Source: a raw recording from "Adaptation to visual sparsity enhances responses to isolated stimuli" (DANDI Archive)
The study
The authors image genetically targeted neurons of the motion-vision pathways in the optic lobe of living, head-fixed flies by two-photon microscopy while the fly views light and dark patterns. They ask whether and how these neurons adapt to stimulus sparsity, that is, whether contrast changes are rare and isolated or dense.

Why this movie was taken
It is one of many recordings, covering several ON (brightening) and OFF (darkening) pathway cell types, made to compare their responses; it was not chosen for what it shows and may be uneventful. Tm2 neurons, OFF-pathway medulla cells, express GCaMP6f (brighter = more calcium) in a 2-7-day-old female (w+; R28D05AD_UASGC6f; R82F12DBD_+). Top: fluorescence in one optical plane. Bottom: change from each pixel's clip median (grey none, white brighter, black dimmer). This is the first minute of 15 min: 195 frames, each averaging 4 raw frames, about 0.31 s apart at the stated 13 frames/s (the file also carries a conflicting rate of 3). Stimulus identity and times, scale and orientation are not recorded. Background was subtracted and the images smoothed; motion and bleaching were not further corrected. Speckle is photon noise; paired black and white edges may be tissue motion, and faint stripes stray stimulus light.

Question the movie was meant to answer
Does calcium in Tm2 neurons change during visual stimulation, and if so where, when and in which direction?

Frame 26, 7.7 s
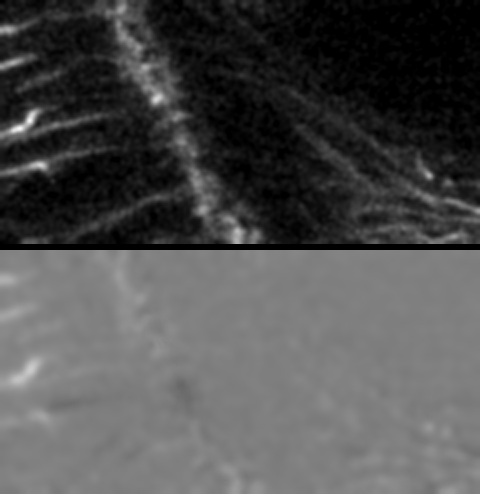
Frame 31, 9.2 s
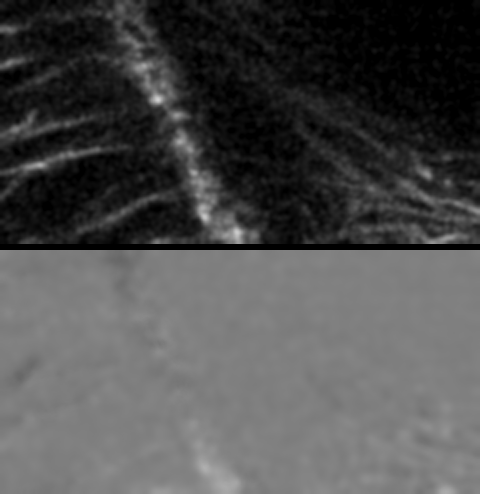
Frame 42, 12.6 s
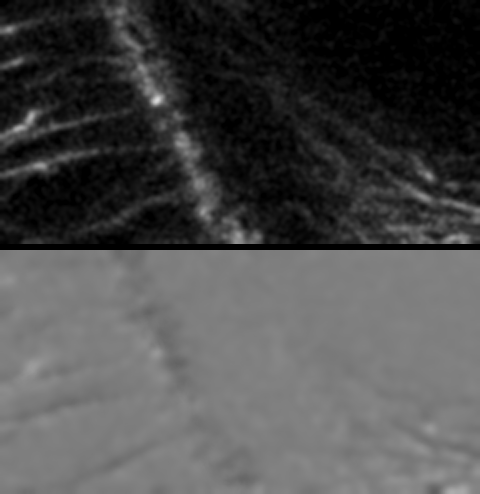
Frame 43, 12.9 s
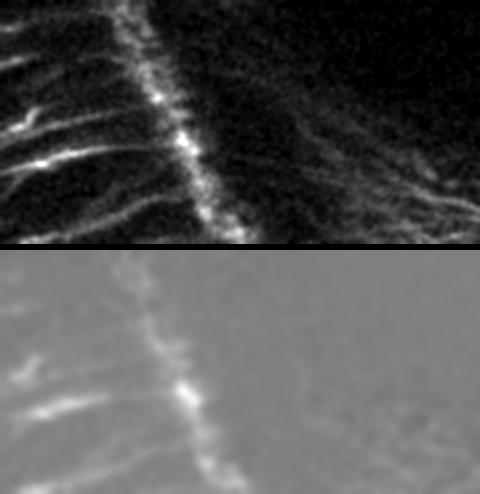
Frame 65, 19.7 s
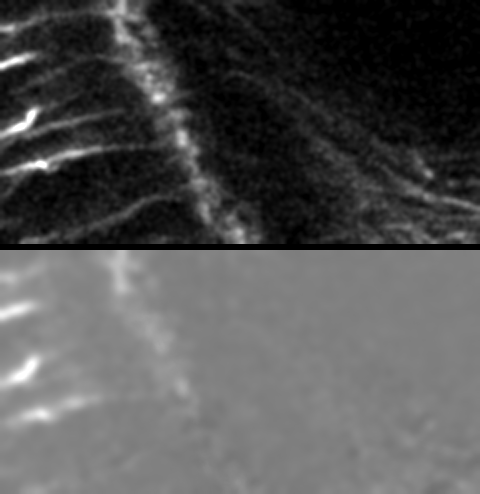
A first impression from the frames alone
Nine brief Tm2 responses reverse their recruitment order each time, in a two-part cycle of about 12 s. Seen: after the opening plateau, upper columns lead near 8, 20, 32.3, 44.3 and 56.6 s, and lower or middle columns lead near 12.9, 24.9, 37.2 and 49.2 s. The gaps alternate at roughly 5 and 7.3 s. Known: Tm2 columns form a retinotopic map and respond mainly to darkening. Inference: a dark edge or feature probably crosses the receptive fields in alternating directions. The unequal gaps would then give the position of these columns along the path. A fixed lag in each cell cannot reverse. The background does not say that the stimulus moves or alternates.

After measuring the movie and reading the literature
Fly vision cells activate in sequence, then reverse
In one fly, a row of visual neurons lit up nine times, from top to bottom and then from bottom to top in turn, as expected if something on the screen swept back and forth across the patch of view these cells watch.

Three tests needed to prove the cause could not be run: there is no stimulus log, no receptive-field map of this plane and no raw 13 Hz data. The order of responses is seen; its cause is inferred.

Tm2 neurons sit in columns that map neighbouring points of the visual field (established knowledge). A feature crossing that field should excite neighbouring columns in order, and in reverse when it returns. In this one fly, after an opening plateau, nine brief responses occur between 7.9 and 56.7 s. The direction of onset along the beaded band flips at all nine, at three onset thresholds and in a cross-correlation that needs no onset fit, although one of its nine lags is nearly zero. Seven of nine slopes individually exceed a simultaneous-response null; those at 8.0 and 37.6 s do not. In 8 of 8 successive pairs, the gap changes along the band with the expected sign.

Could processing have made this? Each lag is only about one displayed frame, and four raw frames were averaged. With that averaging modelled, strict alternation appeared in 2 of 300 runs with no lag and in none of 900 with a fixed lag. The one-minute excerpt limits the count to nine and the full cycle to about two. Smoothing acts on space and cannot reverse timing. Image shifts are under a pixel around responses, although on the left side they differ slightly in sign between directions.

Some measurements cut the other way. The first response hardly involves the upper band and its centroid does not agree; in two others the middle is as early as the bottom. The L5 flashes, meant as a zero-slope control, gave small one-signed slopes rather than zero.

Two of five other movies show waves that reverse: a second Tm2 fly and an L5 fly, at similar times. In the L5 fly, stray light marks flashes and then broad ramps around the waves. Their order is down, up, up, down, so the strict alternation seen here repeats in none of the five.

The interpretation is therefore partly supported. A feature sweeping in both directions is about 92% likely; a stepped sequence of local flashes is not excluded. Nothing shows that the feature is dark, and absolute position cannot be read from the gaps. The 12 s, two-part cycle should be corrected: same-direction intervals alternate between about 12.0 and 12.5 s, more than a 12.2 s beat gives in any of 1000 simulations, so the cycle has four parts and lasts about 24.4 s.

This is ordinary retinotopy. A related study uses edges moving in four directions to select cells. The source abstract does not mention it.

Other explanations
1. Full-field flashes with a fixed latency gradient. Against: sign flips 9 of 9; 0 of 900 simulated runs with a fixed lag alternate. About 1%.
2. Simultaneous responses plus noise and coarse sampling. Against: 2 of 300 simulated runs alternate, and 7 of 9 slopes are individually outside the null. Under 1%.
3. Local contrast changes lit in sequence without real motion, or random contrast. Random contrast: against, by the repeated order. A stepped sequence of local flashes cannot be told from smooth motion here. About 4%.
4. Raster timing. At most 77 ms and always one direction (inference). Under 1%.
5. Tissue motion. The mean shift of the axon side is at most 0.32 display pixel around responses. The left side shifts by up to -0.64 (downward waves) and +0.35 (upward waves) pixel vertically, opposite in sign; this is within the quiet-frame spread of 0.84 and may be registration following brightness, but it is not zero. Brightness rises of 1- to 2-fold above baseline are too large for it. Under 1%.
6. A wave made inside the medulla, or eye or head movement. Against: clock-like timing, and similar wave times in two other flies. About 2%.
7. A light feature, or light and dark ones in turn: not excluded, a variant of the main explanation. It would fit the four-part 24.4 s cycle.

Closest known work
Nearest, PMC13211874 (opened): light and dark edges moving in four directions were shown at the start of T4/T5 recordings to select regions of interest; C2/C3 responded to ON edges moving in eight directions without directional preference, and not to OFF edges. Same: opposite-direction sweeps over columnar optic-lobe cells. Differs: other cells, and the passages read do not plot arrival order across columns. What is left as new: only this particular Tm2 example and its four-part timing.

PMC8371135 (opened): Tm9 receptive fields from ON and OFF bars. Same: local receptive fields in the OFF pathway. Differs: no reversing recruitment order in the passages read.

PMC6823504 (opened): fly neurons imaged at about 13 Hz, scan timing used for finer resolution. Differs: full-field stochastic stimulus.

PMC6107658 (abstract only): photoreceptors form a retinotopic map; anatomy only.

PMC10673857 and PMC8658541 (opened): no match in the passages read.

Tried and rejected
Dark-area noise as a stimulus readout in the main movie: a lower level in the first 4 s, then a step up, but response-locked rises are the same in both directions. Centroid timing: same sign as onset in 8 of 9, opposite at 8 s. Amplitude patterns as a test of a four-part cycle: inconclusive. Constant gap sum as independent proof: withdrawn, since it follows from an equal period at all positions. L5 flashes as a zero-slope control: not clean, slopes -0.08 to -0.47 s, the largest as big as the smallest L5 sweep slope; they do not reverse in 7 of 7 flashes, whereas the four sweeps do. rec_16123894: no isolated responses in that clip.

